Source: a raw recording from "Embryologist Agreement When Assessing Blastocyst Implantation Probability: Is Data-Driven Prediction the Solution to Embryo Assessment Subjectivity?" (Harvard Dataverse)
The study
Embryologists and a model graded videos of human IVF embryos for implantation probability, and three embryologists gave Gardner scores. There are no treatment or control groups. This embryo's grades and outcome are not given.

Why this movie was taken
It is one recording of a collection made for such grading, not chosen for what it shows; it may be uneventful. One living human embryo lies in a round culture microwell of a time-lapse incubator (EmbryoScope-type, inferred). Grey is label-free transmitted light at one focal plane, with no fluorescent marker; the large ring is the well wall. 396 frames, about 10.6 min apart (slightly uneven), run from 0.7 to 70.4 h on the instrument's clock; frame 100 = 18.0 h, 200 = 36.1 h, 300 = 53.7 h. Clock zero is inferred to be insemination. No stimulus or treatment is recorded; insemination method and culture conditions are unknown. A later part with no embryo in view was cut. Pixel size is unknown. The compressed video was shrunk to 360 px, labels blanked, contrast fixed, not registered; abrupt whole-field changes of position, focus or brightness are probably instrumental.

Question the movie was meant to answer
What visible changes does this embryo undergo during the recorded culture period, and when, that an observer could use to assess it?

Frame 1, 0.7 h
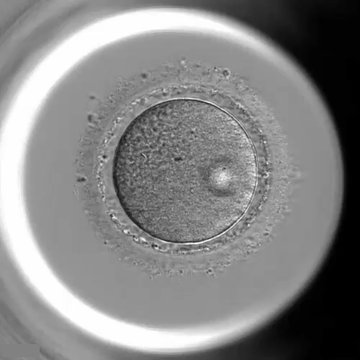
This is a single human egg at the very start of development, a cell of roughly a tenth of a millimetre that carries the proteins, mRNA and mitochondria for its first divisions. Around it lies the zona pellucida, a glycoprotein coat with a ragged outer edge; the granular ring nearer the cell is probably material in the perivitelline space or along the inner zona. Contrast comes only from refractive differences, so molecular events must be inferred from form.

In human eggs generally, sperm entry triggers calcium oscillations that release cortical granules and complete meiosis II. A second polar body is extruded within hours, pronuclei form and later break down, and cleavage follows at about a day, with embryonic genome activation mainly around the 4- to 8-cell stage. The recording tests whether, when and how evenly this embryo takes these steps.

At 0.7 h the egg is one undivided, smooth-edged sphere without visible pronuclei, as expected so soon after the inferred insemination; fertilization itself cannot be confirmed. Its cytoplasm is coarser on one side, with a small dark inclusion, probably a refractile body. The bright, dark-haloed spot off centre could be an out-of-focus polar body over the egg or a vacuole; later frames may decide.

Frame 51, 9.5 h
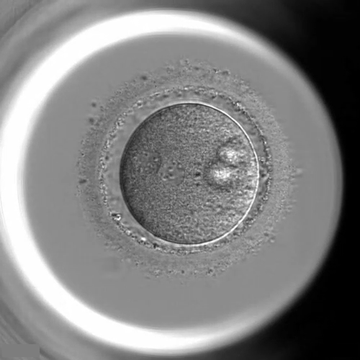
The egg has been activated and is now a zygote with two forming pronuclei, so fertilization, uncertain at first, is now very likely. At 2.8 h a second bright, out-of-focus body appears beside the original spot and persists. This is best read as the second polar body, shed as meiosis II finishes, which makes the original spot most likely the first polar body rather than a vacuole.

Minutes later, at 3.0 h, the cortex bulges far from the polar bodies; the bulge grows until 3.7 h and is gone by 3.9 h. It is probably a fertilization cone, in which actin gathers over the sperm chromatin as the egg finishes meiosis; in mouse eggs the male pronucleus assembles inside such a cone and moves inward as it flattens (PMC7864974). A passing bleb is less likely.

One pronucleus is faint by 8.1 h, and by 8.5 h two adjoining round areas hold small granules, probably nucleolar precursor bodies. The outer pronucleus, on the bulge side, may be paternal. The egg also shrinks by about 3% in diameter between 2.6 and 6.2 h, widening the perivitelline space as the polar body leaves.

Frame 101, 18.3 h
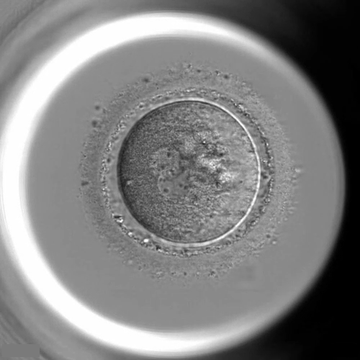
The zygote is bringing its two parental genomes together, and both pronuclei are still intact. They swell and stay in contact while the outer one moves inward, mostly between 9.5 and 15.3 h; the pair turns and settles nearer the centre, still off toward the former bulge side. In human zygotes the sperm centrosome organizes microtubules, along which dynein draws pronuclei together and inward; that is probably the motor here. Two pronuclei at 18.3 h, inside the usual 16–18 h check, support normal fertilization. DNA replication is probably under way or finished, but is invisible.

The cytoplasm also reorganizes. From about 13.9 h the cortex on the polar body side becomes smoother and paler, while coarse material collects beside the pronuclei, probably as mitochondria and other organelles withdraw inward. The nucleolar precursor bodies remain scattered, some near the pronuclear junction.

The bright bodies blur and shift inward, so they may be moving or fragmenting polar bodies; that identification is now less secure. The egg has regained slight width.

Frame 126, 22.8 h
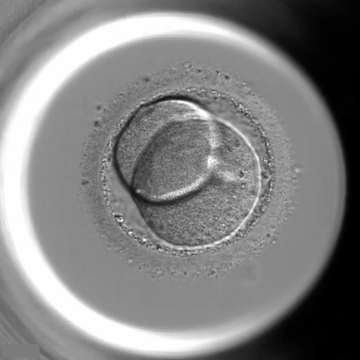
The zygote has completed its first mitosis, or nearly so, and is probably at the two-cell stage. Its nucleolar precursor bodies gather toward the pronuclear junction by 20.5 h, as chromatin polarizes toward the parental interface in other human zygotes. Both pronuclei are intact at 20.6 h; within about ten minutes only a faint patch of one is left, and by 21.0 h both are gone, presumably because CDK1–cyclin B has triggered envelope breakdown almost together in the two. The pale cortex then fills in, so organelles have probably spread outward again.

The cell stays round until 22.6 h while an unseen spindle presumably aligns and separates the chromosomes. By 22.8 h, one frame later, an actomyosin ring has probably cleaved it: two large outlines overlap in a lens, best read as blastomeres lying obliquely, about two hours after envelope breakdown. A third cell, or an unfinished furrow, is not excluded.

Cleavage is early if clock zero is insemination. The bright bodies persist through the cytoplasmic change and lie near the cell boundary afterward, restoring some support for polar bodies.

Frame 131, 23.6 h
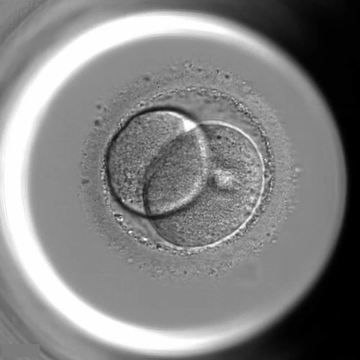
The embryo is now clearly at the two-cell stage: the daughters of the first cleavage are rounding up and settling inside the zona. At 22.8 h their outlines are flattened and angular where they meet; by 23.6 h each is a smooth, nearly complete circle. Their overlap narrows mainly after 23.1 h, and perivitelline space opens in the clefts between them. Cortical actomyosin tension is probably rounding each cell while adhesion between them is still weak. The first blastomere also shifts alongside its sister, so a small turn of the pair may explain part of the narrowing.

No third cell or fragmentation appears, making a three-way cleavage unlikely. The sister nearer the bright bodies looks somewhat larger, so "similar-sized" needs caution, though the oblique view limits comparison. Neither shows a clear nucleus, though envelopes may be re-forming unseen.

The bright material gathers into one blurred patch just off the cell boundary, still consistent with polar bodies near the cleavage plane.

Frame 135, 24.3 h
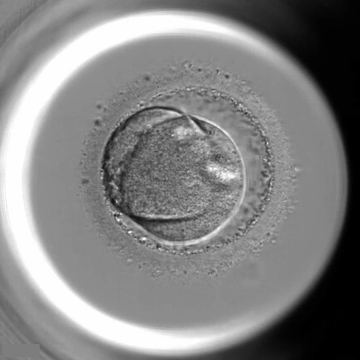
The two blastomeres swing further over one another inside a zona that stays still, and they probably begin pressing together. The larger sister, nearer the bright bodies, slides across its partner mainly between 23.8 and 24.2 h, then slows. Its outer face pulls away from the zona, opening a wide perivitelline crescent, while the overlap grows to cover most of both cells. Because the combined profile shrinks too, the pair has probably tilted toward the line of sight; this is not loss of cytoplasm.

The cells also change shape: the sister is briefly egg-shaped at 24.0 h and smooth again by 24.3 h, while part of its partner's edge within the overlap fades. Relaxing post-mitotic cortical tension and growing E-cadherin adhesion could flatten the contact, although tilt alone could blur that edge.

The rounding at 23.6 h was therefore transient, not settling. The bright patch stretches into a streak that still moves with the cells, consistent with attached polar bodies. No further division or clear nucleus is visible.

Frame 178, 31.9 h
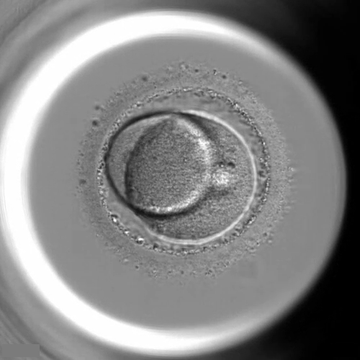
The embryo stays at the two-cell stage, now in the interphase between its first and second divisions, and its blastomeres settle against each other. By 25.6 h the notch between their outlines has largely smoothed, supporting the earlier idea of flattening contact, probably through falling cortical tension and cadherin adhesion, though tilt still contributes. The disc-like area develops from their overlap, so it is probably not a third cell.

The cells then barely move until 30.7 h. By 31.9 h the pair shifts within the zona toward the larger sister's side: that sister's outer crescent narrows, space opens behind its partner, and the overlap shrinks slightly. No furrow appears, so this is probably a small roll.

In human embryos this cycle includes DNA replication and lasts roughly half a day, so nine hours without division is unremarkable. Nuclei remain indistinct. The bright streak shortens into a compact patch beside two small dark bodies, still compatible with polar bodies. The partner's exposed cytoplasm looks smoother at 31.9 h, perhaps from organelle redistribution or a focus change.

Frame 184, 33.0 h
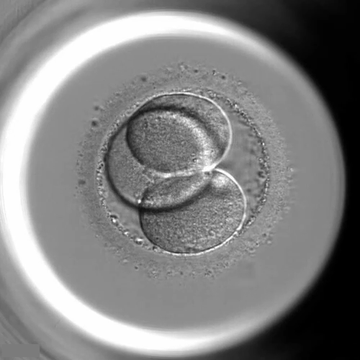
The embryo reaches three cells as the larger sister, the one beside the bright bodies, divides ahead of its partner. Until 32.6 h the sister barely changes shape. By 32.8 h it has lengthened, with both poles nearing the zona and both flanks indented at its waist, and by 33.0 h two similar-sized, rounded daughters meet across a boundary. An unseen anaphase spindle has probably stretched the cell and positioned an actomyosin ring that cut across its long axis. Cleavage took roughly 20 minutes, though the daughters may still share a midbody bridge.

The partner keeps its rounded outline and shows no furrow, so the two cell cycles are slightly out of step, as is common in human embryos. About ten hours since first cleavage is compatible with a full cycle and argues against a rapid, direct cleavage.

A small dark body drifts outward before division and lies near the indentation at 32.8 h, perhaps carried by cortical flow. The bright patch ends beside the new cleft, still compatible with polar bodies. Tiny bright specks at the boundary could be membrane ruffles or minor fragments.

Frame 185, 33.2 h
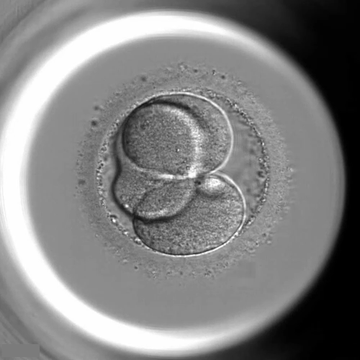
The smaller partner blastomere has now entered its own cleavage, about ten minutes behind its sister, taking the embryo from three cells toward four. At 33.0 h its outer edge is one smooth arc close to the zona. By 33.2 h that edge has pulled inward at the middle, leaving two bulging lobes and a widened perivitelline space. An actomyosin ring is probably constricting there after an unseen anaphase. The opposite side lies near the cleft between the sister's daughters, where overlap obscures any matching furrow, so I count this as cleavage in progress rather than four finished cells.

Such a short lag indicates nearly synchronous second divisions, generally regarded as favourable in human embryos.

The sister's daughters remain separate and broaden toward the partner, probably through cortical relaxation and rearrangement around the dividing cell. The bright body beside their cleft becomes a distinct, dark-rimmed oval, strengthening its reading as a polar body, although a fragment or focus change remains possible.

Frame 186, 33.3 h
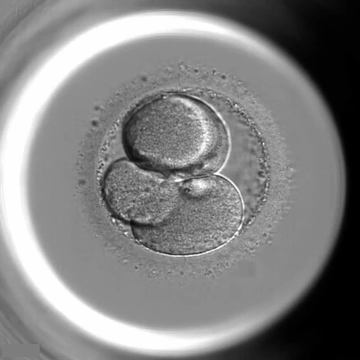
The partner blastomere has now almost certainly finished cleaving, so the embryo reaches four cells about 20 minutes after its sister divided. The shallow indentation of 33.2 h has become a deep cleft: the lobe lying over the polar-body-side daughter rounds up against the zona, while the other slides over the sister's farther daughter until the two outlines almost coincide. The actomyosin ring has probably closed, and stiff post-mitotic cortices are rounding the daughters and pushing them apart within the confined space. A midbody bridge could still link them unseen.

The lobe against the zona is clearly the smallest visible cell, only about three-quarters as wide as the sister's polar-body-side daughter. The partner's furrow was therefore probably off centre, giving its two daughters unequal shares of cytoplasm.

The irregular folds where the upper pair meets the lower cells may be membrane left by the furrow, or minor fragments. The sister's daughters hold their places, so the rearrangement comes mainly from the partner's division. Stacking in depth prevents judging a tetrahedral arrangement. The bright oval stays at the central junction with its dark granule, consistent with an attached polar body.

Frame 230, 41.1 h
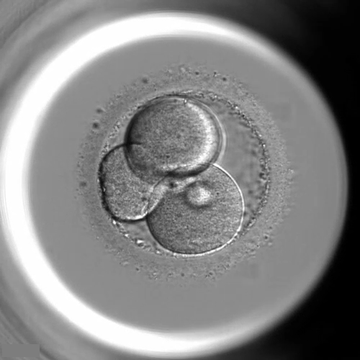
The embryo spends these eight hours in interphase at the four-cell stage, and its blastomeres settle into a closer arrangement. No new furrow appears, which is unremarkable because this cycle commonly lasts about half a day or more in human embryos. DNA replication and early genome activation could be under way, but neither can be seen and nuclei remain indistinct.

The partner's inner daughter and the sister's farther daughter become almost superimposed, mainly by about 38 h, leaving the hidden cell as a thin crescent. The partner's other daughter, still the smallest of the four, slides beneath this pair by 36 h. Cadherin adhesion and softer interphase cortices probably drive the settling, with some rolling. Two stacked cells and two beside them fit a tetrahedron seen along one edge, though depth is unresolved.

Between about 40.6 and 41.1 h the polar-body-side cell rounds up. Its hidden edge appears as a smooth arc that crosses the smallest cell in a thin lens and begins to overlap the stacked pair, so it is nearly a full circle. Rising cortical tension at mitotic entry would do this, as would weakening contact with its neighbours.

The irregular folds reduce to a small strand with dark granules at the central junction, so most were probably transient furrow membrane. Little fragmentation is evident. The probable polar body rounds up by 34.6 h and then stays over its blastomere.

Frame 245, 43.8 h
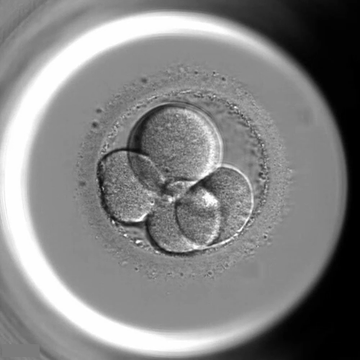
The embryo starts its third round of cleavage and reaches five cells as the blastomere beneath the probable polar body divides first. That cell is still one smooth sphere at 42.3 h. By 42.9 h two rounded outlines overlap in a lens, which is best read as two daughters lying obliquely rather than a third cell. A new notch faces the upper pair where the furrow probably closed.

This blastomere descends from the sister that led the previous round, so its lineage may have kept that lead. Its cycle lasted about 9.5–10 h, much like the one before and too long to suggest a rapid, direct cleavage. The other three show no furrow, so five cells is probably a passing stage.

Before dividing, the cell overlapped the upper pair more; afterward that overlap opens, and the stacked pair shifts inward and slightly apart, probably repacking around the daughters. Folds gather again at the central junction, probably furrow membrane or small fragments. The bright body becomes a blurred patch at the daughters' overlap, so its identity as a polar body is harder to follow.

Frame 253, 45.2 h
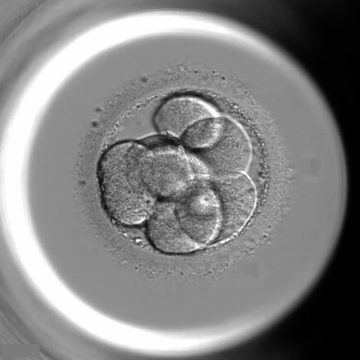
The two stacked blastomeres enter their third division almost together, taking the embryo from five cells to probably seven. The stacked pair and the cell beside it barely change until 44.5 h. By 44.6 h the crescent marking the hidden stacked cell fades. At 44.8 h two outlines overlap in a lens where the stack was, with a jagged new boundary beside them, while a rounded lobe emerges next to the neighbouring cell. By 45.2 h two similar-sized daughters lie against the zona, still overlapping in a small lens, and at least two overlapping profiles fill the centre. Anaphase spindles and actomyosin rings have probably divided these cells, with stiff mitotic cortices forcing the repacking. Stacking leaves the second central daughter less certain.

The neighbouring cell, the smallest of the four-cell stage, keeps its full outline and does not divide. The two divisions trail the first blastomere's by about two hours, so the round is only moderately synchronous, and five cells was indeed a passing stage. The first blastomere's daughters hold their places; the bright body over them is compact again, keeping a polar body plausible. No large fragments are evident, though tiny ones could hide among the new folds.

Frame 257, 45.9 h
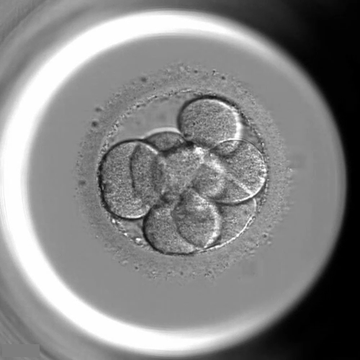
The embryo is repacking after its burst of third-round divisions, as the newest daughters round up and slide into the space available inside a zona that stays still. The two outer daughters that had just separated travel the same way along the zona, fastest before about 45.5 h and then slowing. The leading one rides over the nearest daughter of the first-dividing blastomere, turning their side-by-side boundary into an overlap. The trailing one changes from a flattened dome to a near sphere and leaves perivitelline space behind it. Stiff post-mitotic cortices and still-weak adhesion probably let the cells slip past one another.

No new furrow is obvious. By 45.7 h, however, sharper edges separate the cell opposite from two partly hidden central neighbours, making seven cells likely. Eight remains plausible, with one more hidden by stacking.

The first blastomere's daughters hold their places, but the bright body over them dims into a diffuse patch. It may have shifted in depth, so its polar body identity is again harder to follow.

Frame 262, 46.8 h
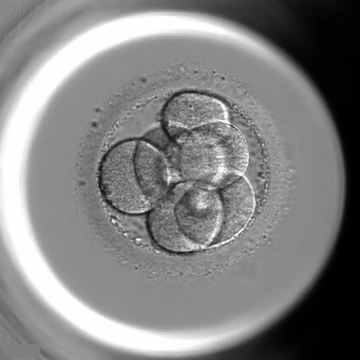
The embryo keeps repacking at what is probably the seven-cell stage, and its newest blastomeres draw inward into a tighter cluster. The leading outer daughter reverses its earlier path: it leaves the zona, fastest between about 46.0 and 46.4 h, and slides back off the first-dividing blastomere's daughter, leaving only a small overlap. It moves deep under or over the trailing sister and across a central cell, opening a perivitelline crescent behind it. The trailing daughter shifts back along the zona and flattens from a near sphere into a dome, so the rounding seen at 45.9 h was transient.

Falling post-mitotic cortical tension and growing cadherin adhesion probably let neighbours spread and pull together. This is ordinary settling, not compaction, since outlines stay distinct. The lower daughters hardly move, which argues against whole-embryo rotation.

No new furrow appears, and the cell opposite remains one large circle. A bright gap beside the central cell may be intercellular fluid or a small fragment. The bright body over the lower daughters becomes compact again, so its dimming was probably a depth shift.

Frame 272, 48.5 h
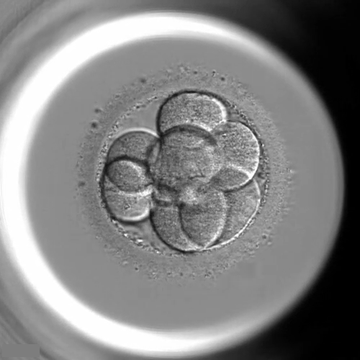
The embryo divides another blastomere, the cell opposite the recently moving daughters. That cell is one large, smooth outline until about 47.5 h; by 47.6 h two smaller outlines overlap there. They slide on one another until about 48.5 h but still overlap across roughly half of each cell. An actomyosin ring has probably cleaved it within one frame interval, unseen because the cut lies obliquely.

This cell can be followed as a single outline from its birth at 33.3 h, a cycle of about 14 h, so this is best read as the last third-round division rather than an early fourth-round one. It brings the embryo to probably eight cells and spreads the round over nearly five hours. The daughters look smaller than most neighbours because their mother was the smallest four-cell-stage blastomere; the pair itself is fairly equal. Seven outlines are distinct, and the crowded centre probably hides an eighth.

The neighbours repack: the central cell pulls away from the new pair and the cell beyond it moves out to the zona, mostly by 47.6 h, probably pushed by stiff mitotic cortices. A small dark-edged body appears at the cleft and becomes folds, probably a minor fragment or furrow membrane. Outlines remain sharp, so compaction has not begun.

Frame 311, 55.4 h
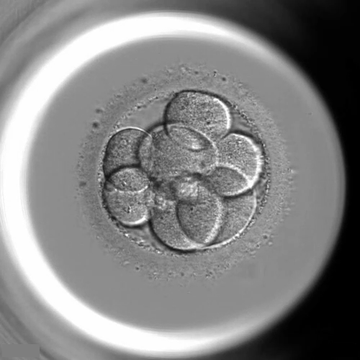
The embryo passes nearly seven hours without an obvious division and settles slowly, most likely in interphase. Human embryos at about eight cells are undergoing major genome activation, which cannot be seen here. The newest pair eases apart: its overlap falls from about half of each cell at 48.5 h to a lens two-fifths of a cell deep, mostly by about 50 h, and then changes little. Meanwhile the central cell edges toward this pair and emerges as one smooth outline, and its two neighbours on the far side draw apart, opening a deep cleft of perivitelline space. Weak adhesion and gradual cortical relaxation probably allow this slippage. Compaction has not begun, since cells remain rounded.

Seven outlines are clear. The central one is broader than the outer cells but only about as wide as the two lower daughters, and narrower than the larger four-cell-stage blastomeres were. It is therefore more likely to have an eighth cell hidden above or below it than to be undivided, although depth leaves both open.

Folds beside the newest pair condense into a small granular clump, probably membrane or minor fragments. One daughter contains persistent refractile specks, perhaps vesicles. The bright body over the lower daughters stays put, still compatible with a polar body.

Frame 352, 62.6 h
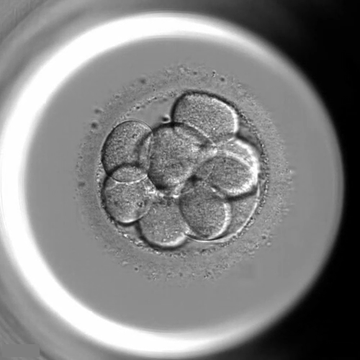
The embryo stays in interphase until about 62.4 h, then begins its fourth round of cleavage. Of the lower blastomeres, the one on the newest pair's side keeps its broad outline and lens-shaped overlap with its neighbour until then. One frame later, at 62.6 h, two smaller outlines, a rounded cell and an oval one, occupy that region with a cleft between them. So sudden a replacement after hours of near stillness is best read as actomyosin-driven cleavage, although no furrow is seen and sliding in depth could also separate the outlines. The cell comes from the lineage that led the third round, so that lead may persist after a cycle of nearly 20 h. At least eight outlines are now distinct.

The central cell's broad outline keeps its width, but from about 60 h a darker profile with straighter faces stands out within it and reaches lower. This could be a second cell hidden there coming into view, or the central cell pressing against neighbours as adhesion grows. Compaction remains absent, since borders stay sharp. The bright body fades from 56.6 h and only fine granules and strands remain at the junction by 62.6 h, so the polar body identification is weaker.

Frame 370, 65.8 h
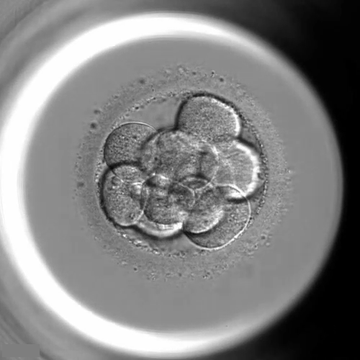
The embryo is well into its fourth round of cleavage, and at least ten outlines are now probable. The blastomere at the lower edge beside the zona, sister of the cell that opened this round, divides between 63.8 and 64.2 h. Its broad, partly hidden outline is replaced by a smooth, rounded cell about four-fifths as wide, which is what halving a sphere's volume would give. The other daughter is presumably among the smaller overlapping profiles that gather centrally. Both daughters of the blastomere that led the third round have therefore probably divided before their neighbours.

The central blastomere appears to divide next: it reaches toward the bottom cell by 64.2 h, an indistinct waist crosses it at 64.8 h, and by about 65.1 h an upper and a lower outline replace it, the lower one lying over the bottom cell. Anaphase and an actomyosin ring probably drive this, though an already separate hidden cell sliding in depth could mimic it.

The lower member of the left-hand pair lengthens by 64.2 h without a furrow, and the outermost upper cells stay whole, so this round is asynchronous. Borders remain sharp: the crowded centre reflects stacking, with possible small fragments, rather than compaction.

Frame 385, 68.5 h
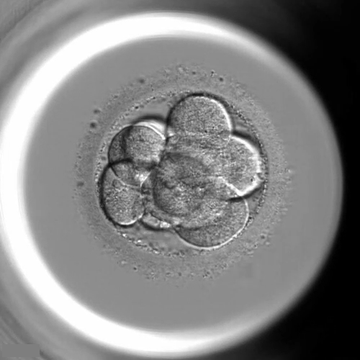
The embryo continues its fourth round of cleavage, and its inner blastomeres begin to press together. Until 68.1 h change is slow: the deep cleft between the two lower inner profiles smooths into one broad contour, mainly by 67.0 h, while the upper central cell edges toward the outermost cell of the left-hand side. Between 68.1 and 68.5 h that region reorganizes abruptly. The upper central outline is replaced by a small, rounded cell lying over the left-hand neighbour and a larger rounded profile nearer the centre. Anaphase and actomyosin cleavage could explain this, but a hidden cell squeezed outward is also possible, so the count stays at ten or more.

Borders between the central cells and the right-hand blastomeres are now harder to trace. Growing cadherin adhesion may be starting to flatten these contacts, though stacking could blur them too. The outer cells keep rounded shoulders and deep clefts, so compaction is at most beginning. Bright folds remain near the lower cleft, probably small fragments.

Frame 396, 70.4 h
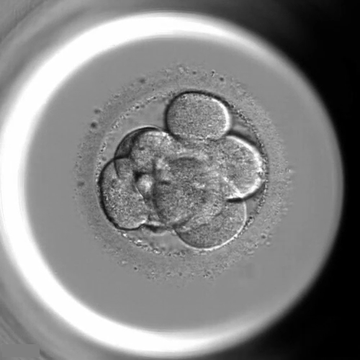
The embryo is drawing its left and central blastomeres into closer contact, an early, uneven step toward compaction. The small cell that had rounded up over its left-hand neighbour loses its sharp inner edge by 69.2 h and spreads toward the centre, closing the bright gap beside the uppermost cell by about 69.5 h. That sequence fits a new daughter relaxing after mitosis, modestly supporting division over squeezing. The upper left-hand cell also draws in from the zona, and the lower one broadens. Cadherin adhesion and cortical actomyosin probably drive this.

A cleft crosses the inner cells at 68.8 h, but by 70.4 h one broad outline dominates there, so stacked cells have probably slid; no new division is established. The uppermost cell instead rounds up between 70.0 and 70.4 h, its lower border sharpening as its overlap shrinks, perhaps entering mitosis or losing contact.

A bright globule at the left junction is probably trapped fluid or a fragment. Recording ends with probably ten or more cells, incomplete compaction and no blastocoel.

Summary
A human egg carries maternal proteins and mRNA through its first cleavages; each division partitions its cytoplasm without growth, and adhesion later draws the cells together. Here the egg probably sheds a second polar body from 2.8 h and raises a fertilization cone at 3.0–3.7 h. Two pronuclei appear by 8.1–8.5 h, move inward and vanish between 20.6 and 21.0 h, presumably for mitosis. First cleavage follows by 22.8 h, and the two daughters shift and settle closer by 25.6 h. The second round is nearly synchronous, three cells at 33.0 h and four by 33.3 h, but the smaller cell divides unevenly. The third begins at 42.7 h, reaches probably seven cells by 45.2 h and ends by 47.6 h with probably eight, though stacking hides the exact count. After a long, quiet interval, probably including major genome activation, a looser fourth round begins between 62.4 and 62.6 h. By 70.4 h probably ten or more cells are present, and some inner contacts broaden. Spindles, actomyosin rings and cadherins presumably drive this but are unseen.

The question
The movie answers this partly. It clearly shows two pronuclei (8.5–20.6 h), their disappearance (by 21.0 h), two cells (22.8–23.6 h), three and four cells (33.0–33.3 h) and the start of the third round (42.7 h). An observer could also assess the short second-round lag, the roughly ten-hour second cycle, the unequal four-cell-stage blastomeres and the low visible fragmentation, as at 41.1 h. The two-, four- and five-cell times run ahead of means of 27.2, 40.0 and 52.0 h for transferred human blastocysts (PMC4074839). Cell counts late in the third round and the fourth round (62.4–70.4 h) are uncertain, because stacking in one focal plane hides cells. At 70.4 h rounded outer cells mark incomplete compaction, with no blastocoel. Blastocyst quality, implantation probability and outcome cannot be judged. Absolute times depend on the inferred clock zero.

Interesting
1. One lineage keeps dividing first. The larger two-cell blastomere, beside the probable polar bodies, leads the second round; its descendant leads the third (42.7 h), and that cell's two daughters are probably the first to divide in the fourth (62.4–62.6 and 63.8–64.2 h). Inherited cytoplasm or cell size could set this tempo. I am confident for two rounds, less for the fourth. Nuclear-labelled lineage tracing in donated embryos could test it.

2. The smallest cell divides last. The smaller two-cell blastomere cleaves unevenly at 33.3 h, and its outer daughter, about three-quarters as wide as the sister's polar-body-side daughter, takes about 14 h to divide (47.6 h) where that daughter took under 10. Its small daughters thus need no extra division to explain them. Unequal cytoplasm may delay division, or both may reflect some other difference between the lineages. Confidence in the size difference is good, in the cause low. Three-dimensional volume measurement with chromosome imaging could distinguish these.

3. The cortex on the polar body side clears from about 13.9 h and refills by 21.3 h, just after the pronuclei disappear. This resembles the cytoplasmic halo of human zygotes, whose absence was associated with fewer live births in one cohort (PMC8620661). Organelles may gather around the pronuclei on microtubules, then disperse at mitotic entry. The clearing is moderately certain, its cause less so. Live mitochondrial imaging in donated zygotes, with reversible microtubule disruption, could test this.

